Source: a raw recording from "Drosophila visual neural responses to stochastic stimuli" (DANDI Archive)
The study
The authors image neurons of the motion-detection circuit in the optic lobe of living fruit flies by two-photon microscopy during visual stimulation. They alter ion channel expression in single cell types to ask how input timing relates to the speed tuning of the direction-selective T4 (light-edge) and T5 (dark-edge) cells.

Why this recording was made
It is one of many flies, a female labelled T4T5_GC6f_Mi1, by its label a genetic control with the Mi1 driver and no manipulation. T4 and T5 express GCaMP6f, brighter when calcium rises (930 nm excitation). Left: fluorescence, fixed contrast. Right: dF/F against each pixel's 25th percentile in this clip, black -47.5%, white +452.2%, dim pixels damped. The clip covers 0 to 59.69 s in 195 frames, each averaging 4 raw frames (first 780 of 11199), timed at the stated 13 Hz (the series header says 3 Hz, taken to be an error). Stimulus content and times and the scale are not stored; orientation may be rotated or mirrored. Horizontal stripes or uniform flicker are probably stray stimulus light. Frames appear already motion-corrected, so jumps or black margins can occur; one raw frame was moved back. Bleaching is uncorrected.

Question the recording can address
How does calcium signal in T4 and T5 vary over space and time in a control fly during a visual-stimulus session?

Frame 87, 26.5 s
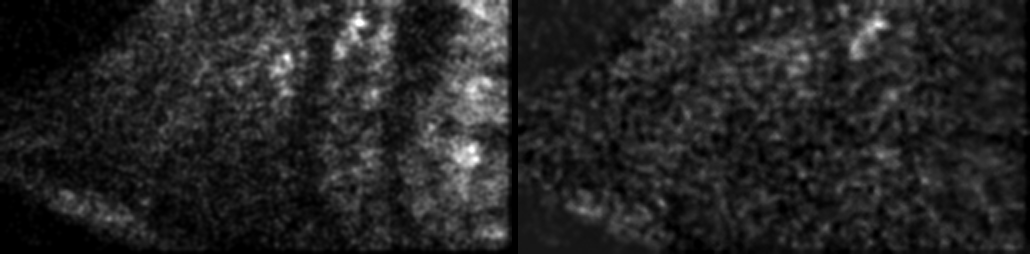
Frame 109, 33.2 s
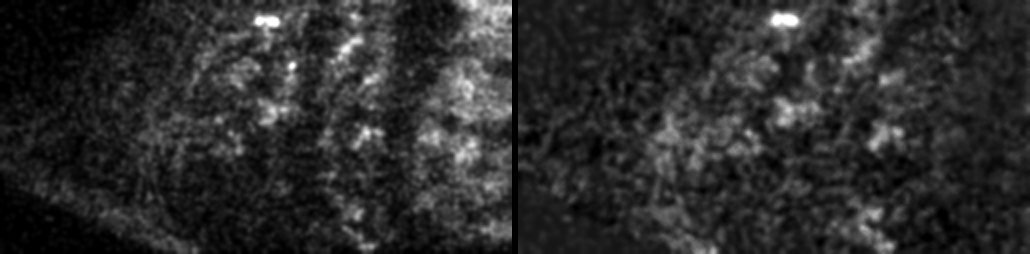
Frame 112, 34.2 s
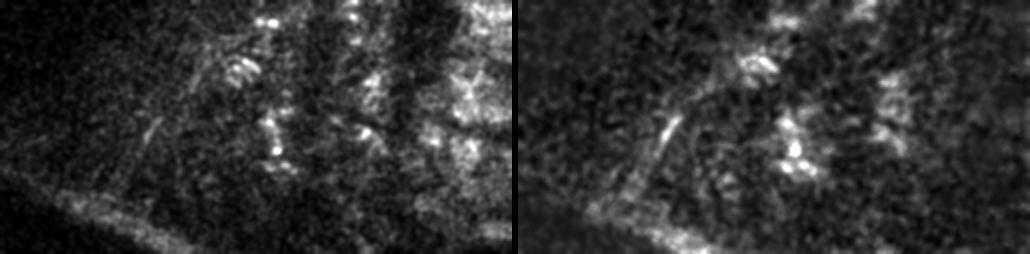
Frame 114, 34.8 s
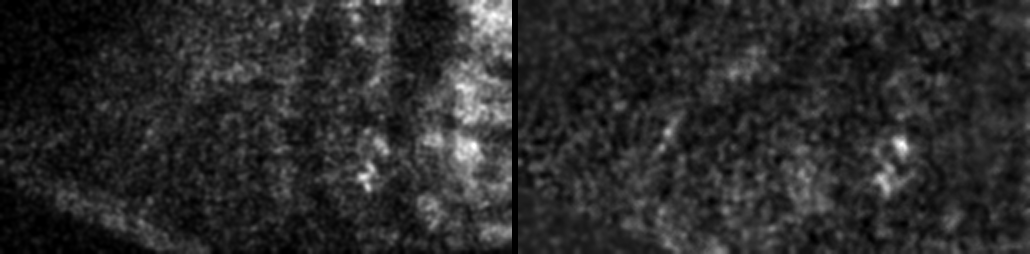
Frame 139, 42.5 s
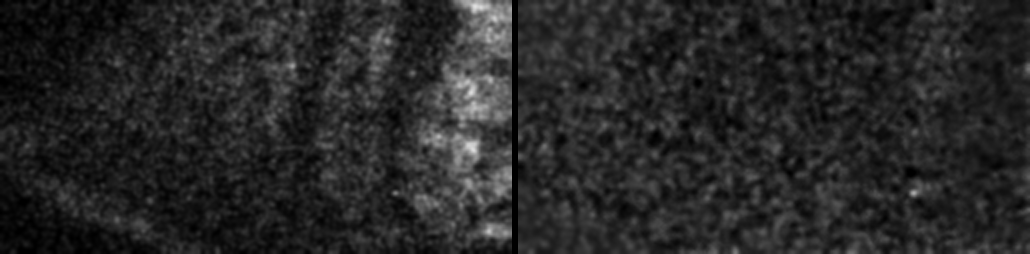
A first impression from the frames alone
The light-edge strip also responds late, as the screen settles to dark. Seen: at 26.5-27.1 s and again at 50.2 s, after stray light has reached its low level, dF/F rises in a tip-ward segment of the lower strip. An oblique neuropil fibre is visible at 27.1 and 50.2 s, and the upper neuropil-edge spot and upper band are active at the same times. The notes read this strip as a light-edge (T4 dendrite) compartment and the late spot as a dark-edge tail. Inference: the late response may be a T4 response to a small brightening hidden in the stray light, such as a return from black to grey or a new trial starting, or to release from dark-edge inhibition. Otherwise the strip is not purely T4. Either way the T5-tail reading is weakened.

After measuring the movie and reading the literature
Light-edge motion neurons also fire near darkness onset
In two of three usable control flies, a patch of what are probably the fly's brightening-detecting T4 motion neurons lit up as the screen finished going dark, about 1.5 to 4 seconds after the layer that answers darkening had peaked; the trigger is unknown.

What cannot be tested comes first. There is no stimulus log, no T4-only or T5-only label and no reference channel, and only the first 60 s is available. Cell identity is inferred and the trigger is untested.

Stray screen light rises and falls with a period near 24 s and serves as a rough stimulus clock. The lower strip answers light rises far more than falls, and the upper-left margin does the reverse. I therefore take the strip as T4 dendrites in the medulla and the margin as T5 dendrites in the lobula.

The reader's observation holds in 2 of 2 light falls here. Strip roughly 60-140 px from the tip brightens as each fall ends, peaking at 26.5 and 50.5 s; its core gains 63% and 80%. The first event begins with 9% of the light range left, the second with 3%. Strip further from the tip answers light but not this.

A correlation map links the strip to the oblique fibre and the lobula plate spot. The spot is not a clean T4 marker in this fly, because it answers falls more than rises. The T5 margin also stays 18-50% raised late, and 48 of 304 patches respond in both late windows. So the T5-tail reading is weakened for the strip, not for the spot.

One other control, rec_15982567, repeats the pattern in 2 of 2 falls. Its strip peaks about 3 s after its T5 margin, and its spot does answer light. Its second event begins with 22% of the light range still to fall, so 'after darkness' is too strong. Another control, rec_15983250, shows it in 0 of 2 falls. The total is 4 of 6 falls and 2 of 3 usable controls; three movies could not be used.

Processing is an unlikely source. Shifts are at most 0.7 px in the late windows, no strip pixel is clipped, and values came from the fluorescence panel, so the dF/F baseline does not matter. Averaging four raw frames limits timing to about 0.3 s and could smear onsets but not create events of 1-3 s. The 60 s excerpt limits the number of falls. A focus change is unlikely but not excluded.

The proposed hidden brightening is neither found nor excluded. Patches near the strip rose slightly in this clip, but the far corner did not, and the second fly gave mixed signs. An unlogged display event fits the similar delays and the activity at recording start. A T4 response to darkening fits the missing brightening. The nearest opened paper, PMC8371135, describes contrast-opponent T4/T5 fields. What would be new is the patch-restricted late T4 calcium event, if a stimulus log rules out a display cause.

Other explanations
1. T4 response to the dark edge, or release from dark-edge inhibition (about 30%). For: no brightening established; in rec_15982567 the second event starts at 48.3 s with 22% of the light still to go, so it can overlap the fall; contrast-opponent T4/T5 fields are described (PMC8371135). Against: only part of the light-responsive strip does it; a third control does not; a similar signal at clip start lacks a recorded fall.
2. Mixed strip with T5 dendrites in its tip-ward part (about 15%). For: the extreme tip (0-50 px) answers falls at about 23 and 47 s, and the core segment rises a little during falls. Against: the core is strongly light-driven and peaks after the visible T5 margin.
3. T5 tail or slow indicator decay (about 4% for the strip). Against: the main strip is near baseline just before each rise. For: the T5 margin has not fully decayed, and the spot may carry T5 signal.
4. Focus, motion or stray-light artefact (about 4%). Against: shifts at most 0.7 px, cross-profile, bead, local restriction, repeat in a second fly. For: small soma and gap rises, and no reference channel.
5. Spontaneous activity (about 2%). Against: four of four falls in two flies; strip traces of the two flies correlate at r = 0.63 in fall and dark epochs, against at most 0.55 for shifts of 10 frames or more; only the one-frame shift did as well.

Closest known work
Nearest opened: PMC8371135 (passages). Same: it states that T4/T5 have excitatory and inhibitory subunits with opposite responses to ON and OFF, so a T4 effect of darkening is expected in principle. Differs: its own work is on T5 inputs. Left as new: a patch-restricted late calcium event followed from dendrite layer to lobula plate, if it is T4 and not display-driven.

Others, each opened only at passages:
- PMC5582866: T4 and T5 directional selectivity with ON and OFF edges; no late T4 dark-edge response in the passages read.
- PMC13211874: T4 and T5 calcium with ON and OFF flashes and edges, and feedback suppression; no end-of-sweep event in the passages read.
- PMC5737883: reverse-phi and mixed contrast; different stimulus and readout.
- PMC6917495: T5 whole-cell recordings with dark bars.

From memory, unchecked: work on T4/T5 responses to non-preferred contrast (Gruntman and colleagues, 2021). A search for that title did not return it. It may already cover the biological reading.

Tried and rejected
- Lateral shift: rejected. Large shifts occur elsewhere (4.7 px in rec_15982567 during its first fall) but not in the late windows.
- Stray light leaking into the strip: rejected; light holds give about -2%.
- Display clipping: rejected; no strip pixel at 255.
- Large hidden brightening: not found in three flies or in the far corners of two. The first main-clip patch lay too close to the strip and was dropped.
- Indicator tail in the main strip: rejected.
- Universal effect in controls: rejected; 0 of 2 falls in rec_15983250, where the same measurement finds strip rises of +44 to +109% to light. That strip also rose 26-29% near its tip during the second fall, not late.
- Random strip bursts: the main strip exceeded +35% only at clip start, around light rises and at the two late times.
- Reading the paper: failed.

